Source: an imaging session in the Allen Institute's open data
# A familiar picture, repeated long enough, recruits extra cells in the upper visual cortex

Visual cortex is expected to tire of a picture shown again and again. In this mouse, some cells did. But the cells that carried the picture from flash to flash lost only about 15% of their response, and one group slowly grew stronger. These cells lay 175–275 µm deep and were most active in the blank just after each flash. Beyond about 17 seconds of repetition, if the mouse was running, cells that had been silent joined in, some holding a high calcium level until the picture changed. In the longest series, the number of strongly active cells at these depths nearly doubled.

Much of what looked like fatigue had another cause. The mouse stopped running to collect its rewards, and when it stopped, visual responses fell by about 60% within a second.

## The circuit and the experiment

The primary visual cortex (V1) receives the eye's signals through the thalamus, chiefly in layer 4. Layer 4 drives layer 2/3, whose excitatory cells excite one another and project to higher areas such as the neighbouring lateromedial area (LM). Local inhibitory cells control how strongly they respond. Among these, somatostatin cells inhibit the excitatory cells, and VIP cells inhibit the somatostatin cells.

This session followed 1,008 excitatory cells in one six-month-old male mouse, 692 in V1 and 316 in LM. The cells made the calcium indicator GCaMP6f, and were imaged about 11 times a second at four depths in each area: 75, 175, 275 and 340–345 µm. Depth is only a rough guide to layer. The 175 µm planes lie in layer 2/3, the 275 µm planes near its lower border, and the deepest probably in layer 4 or upper layer 5.

For an hour, one of eight natural pictures flashed for 0.25 s every 0.75 s, with grey in between. The mouse earned water by licking when the picture changed. About one flash in 25 was left out. Five minutes of grey screen came before and after, and a short film closed the session. The pictures were very familiar, from 30 earlier sessions.

The mouse was impatient. Each premature lick postponed the next change, so a series of one picture, typically 15 flashes long, could stretch to 113. For 52 minutes it caught 99 of 185 changes and licked at 3 of 26 sham changes. Then it quit, ignoring the last 48 changes while it kept running. These habits gave the cortex unusually long exposures, and a final stretch with the same pictures but no licks or rewards.

## Many cells answer after the picture has gone

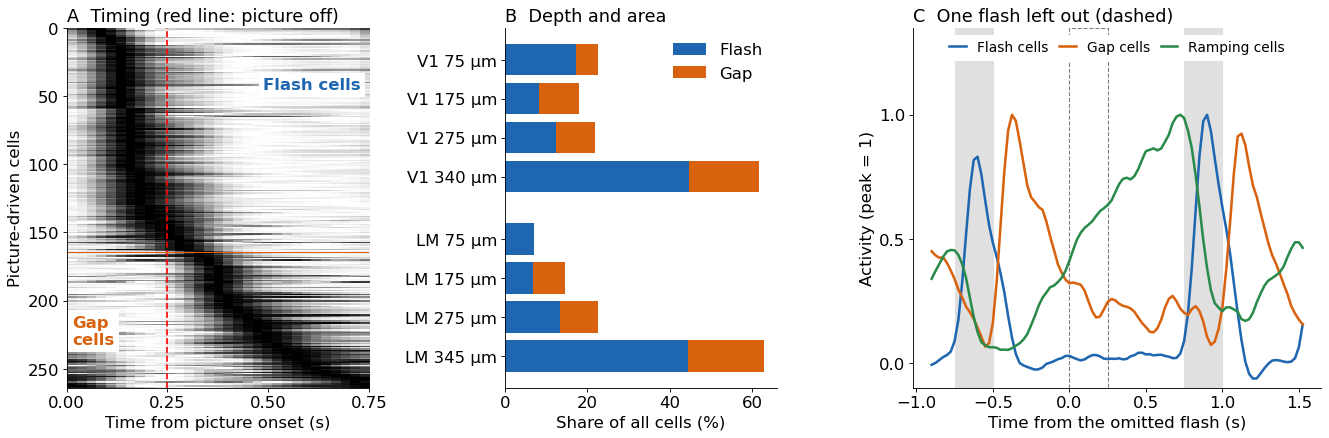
A quarter of the cells (264) were picture-driven, meaning that one picture reliably raised their fluorescence at least 5% above the level for a typical picture. Four in five of them met that mark for only one of the eight, and each picture recruited 2–5% of the population. Depth mattered more than area. In the deepest planes 62% of cells were picture-driven, against 17–22% at the three shallower depths, and the pattern was similar in V1 and LM (panel B). Quiet cells are harder to find at depth, which may inflate the difference.

The driven cells spread their activity across the whole cycle (panel A). The 164 “flash cells” peaked at a median of 0.15 s after picture onset. The other 100, the “gap cells”, peaked after the screen had returned to grey, at a median of 0.46 s. The two names divide a continuum, but a cell's place in it was stable: 98% fell on the same side in separate halves of the data. Gap cells made up 54% of driven cells at 175 µm and 28% in the deepest planes, with nearly the same proportions in both areas.

As a group, gap cells needed the picture to have appeared. When a flash was omitted they produced no peak, and their activity sank to about a third of its usual level (panel C). The likeliest explanation is a response to the picture's disappearance, either inherited from earlier in the visual pathway or produced by a rebound from inhibition. Because every flash lasted the same time, a long fixed delay from onset cannot be excluded. Either way, the blank between flashes has its own picture-specific population.

## Repetition slowly strengthens the gap cells and then recruits more cells

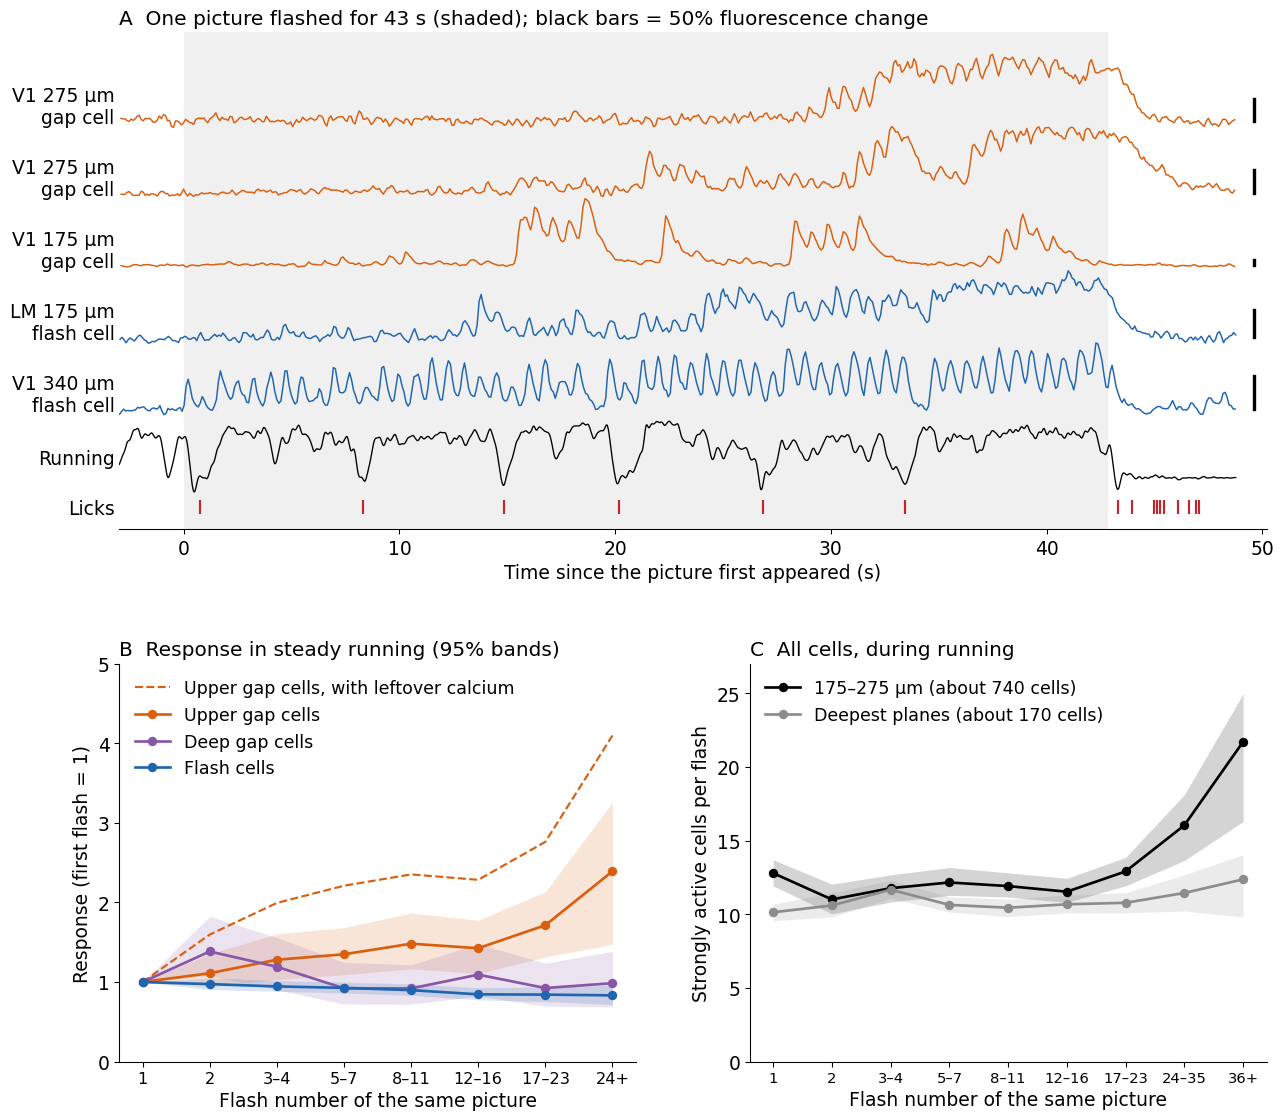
Panel A shows selected cells during one of the most striking series. A deep flash cell answers from the first flash to the last. Four shallower cells start near silence and come on between about 10 and 30 s, although the mouse runs in much the same way throughout, pausing only for an occasional lick.

The early growth was modest (panel B, which uses only flashes during steady running, and trials other than those that identified the cells). In gap cells at 175–275 µm, fluorescence stood at about 2.4 times its first-flash level by flashes 8–11. But their calcium signal faded slowly, with a time constant of about 0.6 s, so each response rode on the remains of the last. With that leftover removed, the response was 1.1 times the first on the second flash and 1.5 times by flashes 8–11 (95% interval 1.2–1.9). It reached 2.4 times (1.5–3.3) from flash 24 onward, about 3 in V1 and 1.6 in LM. Deep gap cells rose briefly and returned to their starting level, while flash cells slowly lost about 15%.

The early growth appeared for all eight pictures, but mainly in cells that started weak, and within single series only about one gap cell in ten grew significantly while half as many declined. It was similar, though less certain, after the mouse had quit (1.5 times, interval 1.0–2.2), so it probably needs neither licking nor reward.

The late recruitment is clearer, and shows up without selecting any cells (panel C). At 175–275 µm, about 12 of 737 cells were strongly active on a given flash during running, meaning more than 20% above resting fluorescence. That number held steady for some 17 s. It then rose to 16 on flashes 24–35 and to 22 on later ones. In the deepest planes the count stayed between 10 and 12. Late flashes recruited more upper-layer cells than early flashes of the same picture in 38 of 45 long series, even with gaze, pupil size, speed and time in the session matched. About 60% of the increase came from cells that did not otherwise count as picture-driven.

The recruits belonged to the picture. Long series of the same picture tended to draw in the same cells, and different pictures drew in different ones. On eight occasions when the mouse missed the change after a long series and ran on, the count fell from 25 to 12 within two flashes. The first response to the new picture was no larger than after a short series. Running seemed to be needed too: in long series spent standing, nearly all early in the session, the count rose only from 5 to 6.

The effect was uneven. Six series supplied two thirds of the extra activity, and in gap cells the late rise was clear for only four of the eight pictures. Long series also arose because the mouse kept licking early, so a mounting expectation of reward could contribute.

Other work offers a mechanism. Heintz and colleagues (2022) found that during a 10 s grating about as many layer 2/3 cells in V1 gain strength as lose it. They traced the gain to changing inhibition from a subset of somatostatin cells. My guess is that inhibition onto the cells representing the current picture slowly weakens here, until mutual excitation draws in cells that were below threshold. That would explain why the recruitment is concentrated in the upper layers. No inhibitory cells were recorded, so the idea is untested.

## The gain follows running within a second

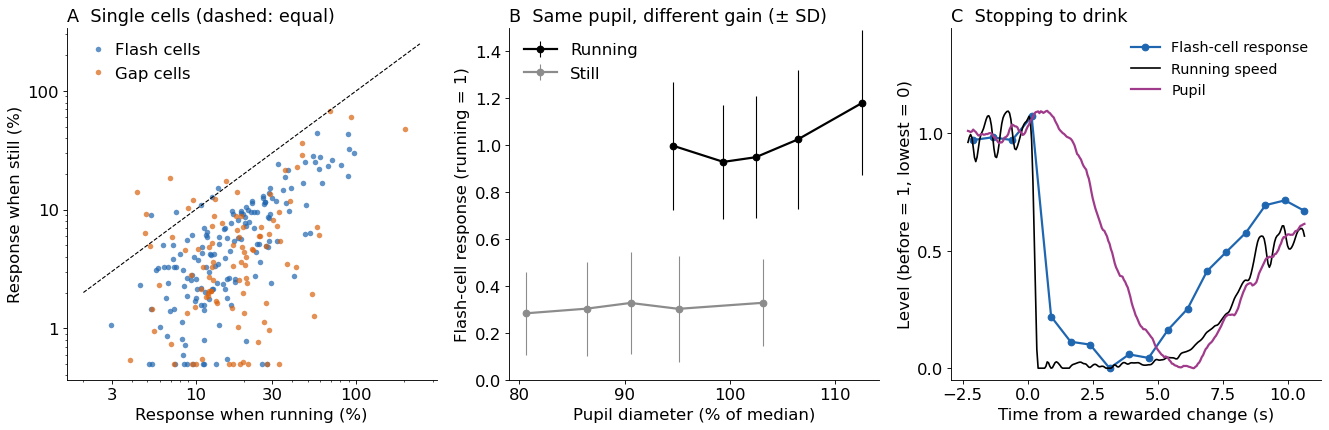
When the mouse stood still, the median picture-driven cell gave 28% of the response it gave during running, and 95% of cells were weaker (panel A). The fraction was similar in V1 (27%) and LM (31%). Even cells chosen for responding well at rest responded 2.1–2.4 times more strongly during running. Much of the gain came with the first steps. With the typical running response set to 1, flash cells gave 0.34 at rest, 0.67 at 2 cm/s and 1.14 at 27 cm/s.

Pupil size, the usual index of arousal, did not account for this (panel B). At matched pupil size, flash cells gave 0.31 at rest and 0.95 during running, and matching gaze as well left the difference intact. Speed predicted 58% of the flash-to-flash variation in their joint response, pupil size 25%, and the two together 61%. Running is only one part of a change of state, however, and pupil, gaze, reward and brain movement combined predicted nearly as well as speed. Rapid eye movements were infrequent, about four a minute, and the response on flashes close to one was unchanged.

Timing separated running from pupil size most clearly (panel C, where each trace is scaled to its own fall). After a rewarded change the mouse halted, and the response to the very next flash dropped to 0.39. The pupil had not yet begun to shrink and took about 3 s to get halfway. Responses stayed low for around five seconds. Drinking may add some suppression, since the median cell gave 20% of its running response just after a reward and 38% when the mouse stood without licking.

The gain also began to recover before the wheel moved, reaching 0.64 on the flash before a bout of running. That suggests a central signal accompanying the decision to move, although the wheel would miss small shifts of posture. Locomotor gain is well known and is often attributed to VIP cells lifting inhibition, although somatostatin cells also become more active with running during visual stimulation (Pakan and colleagues, 2016). What stands out here is how tightly the task ties the gain to reward: every success turns the cortex down. Little information about these eight pictures is lost. The population identified the picture on virtually every flash during running and on about 95% at rest.

## Over the hour, responses grew as the mouse ran more

Flash-cell responses rose by 60% from the first ten minutes to the last ten. Over the same period, the share of time spent running rose from 20% to 85%. With behaviour held constant, the growth largely disappeared. Responses during running were about 0.8 at first, when the mouse moved slowly, and stayed between 1.0 and 1.1 from minute 20 onward, including the stretch after it quit. Responses at rest showed no clear habituation either. When the mouse stood without a recent reward, they were about 0.45 at the start, middle and end of the hour.

Preferences were fairly stable, with 81% of driven cells favouring the same picture in the last quarter of the task as they had in minutes 15–26. An hour of repetition therefore leaves little mark on the average response. The build-up within a series behaves like a short-lived state of the circuit that starts afresh with each new picture.

## The cortex signals a change whether or not the mouse licks

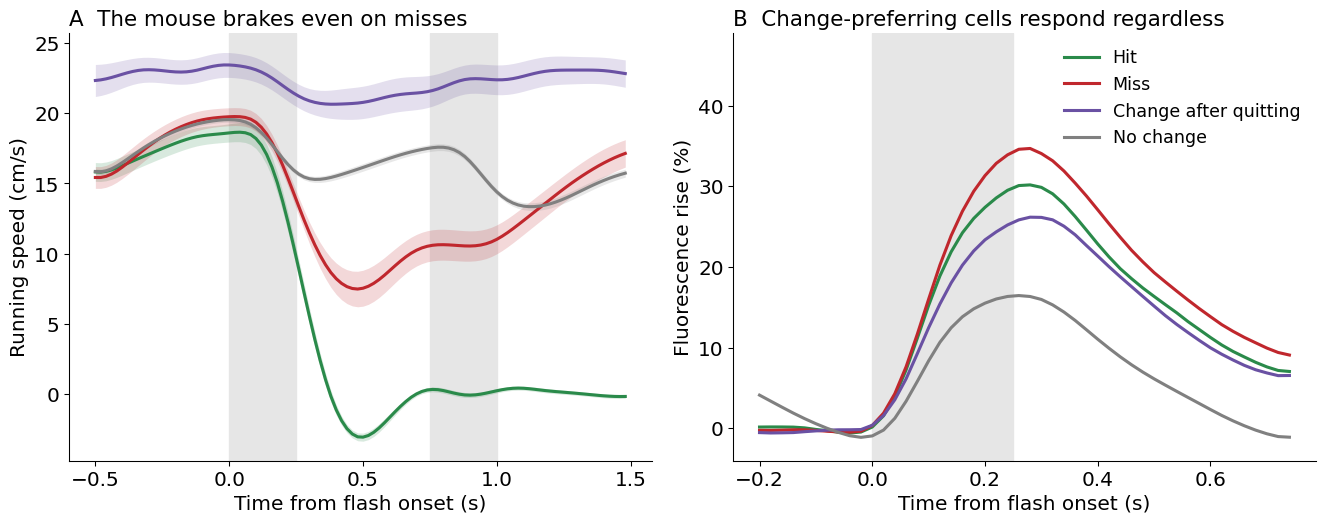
A minority of cells adapted in the textbook way. Seventy-three (7%) responded more to a picture's first appearance than to its repeats, and 67 of these did so for just one picture. In held-out trials, such cells rose 28% in fluorescence on the first flash, 16% on the second and 13% by the tenth. Across all cells, a changed picture evoked 1.4 times the activity of a repeat during running. Set against the five flashes that actually followed it, when the mouse was often standing and drinking, the factor was about 2.3. Roughly half of the apparent adaptation thus came with the stop.

The change response did not predict the lick (panel B). Averaged over the response, change-preferring cells rose by 26% on hits, 29% on misses and 23% after the mouse had quit. The population identified the new picture on at least 99% of changes in all three conditions.

The wheel suggests that many misses were not failures to see (panel A). On 59% of missed changes during running, the mouse cut its speed by more than half, against 11% of repeats without a lick. Braking after a change began at about 0.2 s, well before the typical lick at 0.48 s. After the mouse quit, it braked on fewer than one change in ten, though the cortical signal remained. The step from seeing a change to acting on it probably lies downstream of these cells, or in features of their activity too fine for this recording.

Hu and colleagues (2021) proposed that mice solve this task through synaptic depression: a new picture arrives through rested synapses and so evokes a larger response. That predicts that a pause should mimic a change, and it did. The flash after an omission evoked 1.2–1.35 times the usual activity. The mouse braked on 66% of such flashes and licked on 31%, against 17% and 7% of all ordinary repeats.

## Cells that ramp during an omission also like a grey screen

Only 20 cells (2%), about half of them also gap cells, increased their activity when a flash was omitted (first figure, panel C). Their ramp began in the ordinary blank before the flash was due, ran on through the omission, and was cut off by the next picture. It was as large after the mouse had quit as it was during running in general.

Three quarters of these cells were also recurrently active during the five minutes of grey after the task, when there was no flash to expect. Only 12% of all cells were. The simplest reading is that pictures suppress them and grey releases them, with no need for a signal of surprise. This agrees with electrical recordings in the same task, in which visual cortical firing ramps through an omission without interruption (Nitzan and Buzsáki, 2025). VIP cells ramp similarly with familiar pictures (Garrett and colleagues, 2020) and could supply the release.

The grey screen also separated the two driven groups: 37% of gap cells were recurrently active on it, but only 4% of flash cells. Gap cells that were quiet on grey still built up with repetition, so a liking for grey does not explain the build-up.

Otherwise, activity without a stimulus bore only a faint trace of the pictures. On the grey screen after the task, cells preferring the same picture were more correlated than cells preferring different ones, but by just 0.002. No excess was detectable before the task. The mouse mostly stood during the first grey period and ran during the second, so the difference cannot be credited to the hour of repetition.

## Half of the quiet cells answer a film

The closing film, a 30 s clip shown ten times, reliably drove 510 cells, about half the population. They included 49% of the cells that no picture had driven, close to the 56% among picture-driven cells. How strongly a cell answered the pictures said little about how strongly it answered the film.

Much of the film's advantage was variety. Eight half-second moments from it drove 24% of cells above a 10% fluorescence rise, against 19% for the eight pictures, measured in the same way. The pictures had the benefit of running, whereas the mouse stood for about half the film. The remaining advantage lay near the surface, with 30% against 15% at 75 µm but 45% against 49% in the deepest planes. Narrow tuning is therefore probably the main reason so many cells ignored the pictures. Familiarity may further suppress the superficial cells, but the film also differed in motion and content.

## How far this goes

These are observations from one mouse on one day. Calcium signals exaggerate bursts and miss isolated spikes, so the ratios above are not ratios of firing rates. The size of the early growth depends on how much lingering fluorescence is put down to the indicator, but the indicator cannot readily explain a cell that stays silent for 30 s and then turns on. Mice of this genotype occasionally have epilepsy-like cortical events (Steinmetz and colleagues, 2017). The build-up here was slow, involved a few percent of cells and depended on the picture, unlike those brief widespread events, but unusual excitability remains possible. Long series of fixed length, independent of the animal's licking, would show whether the late recruitment is a general property of the upper cortical layers.

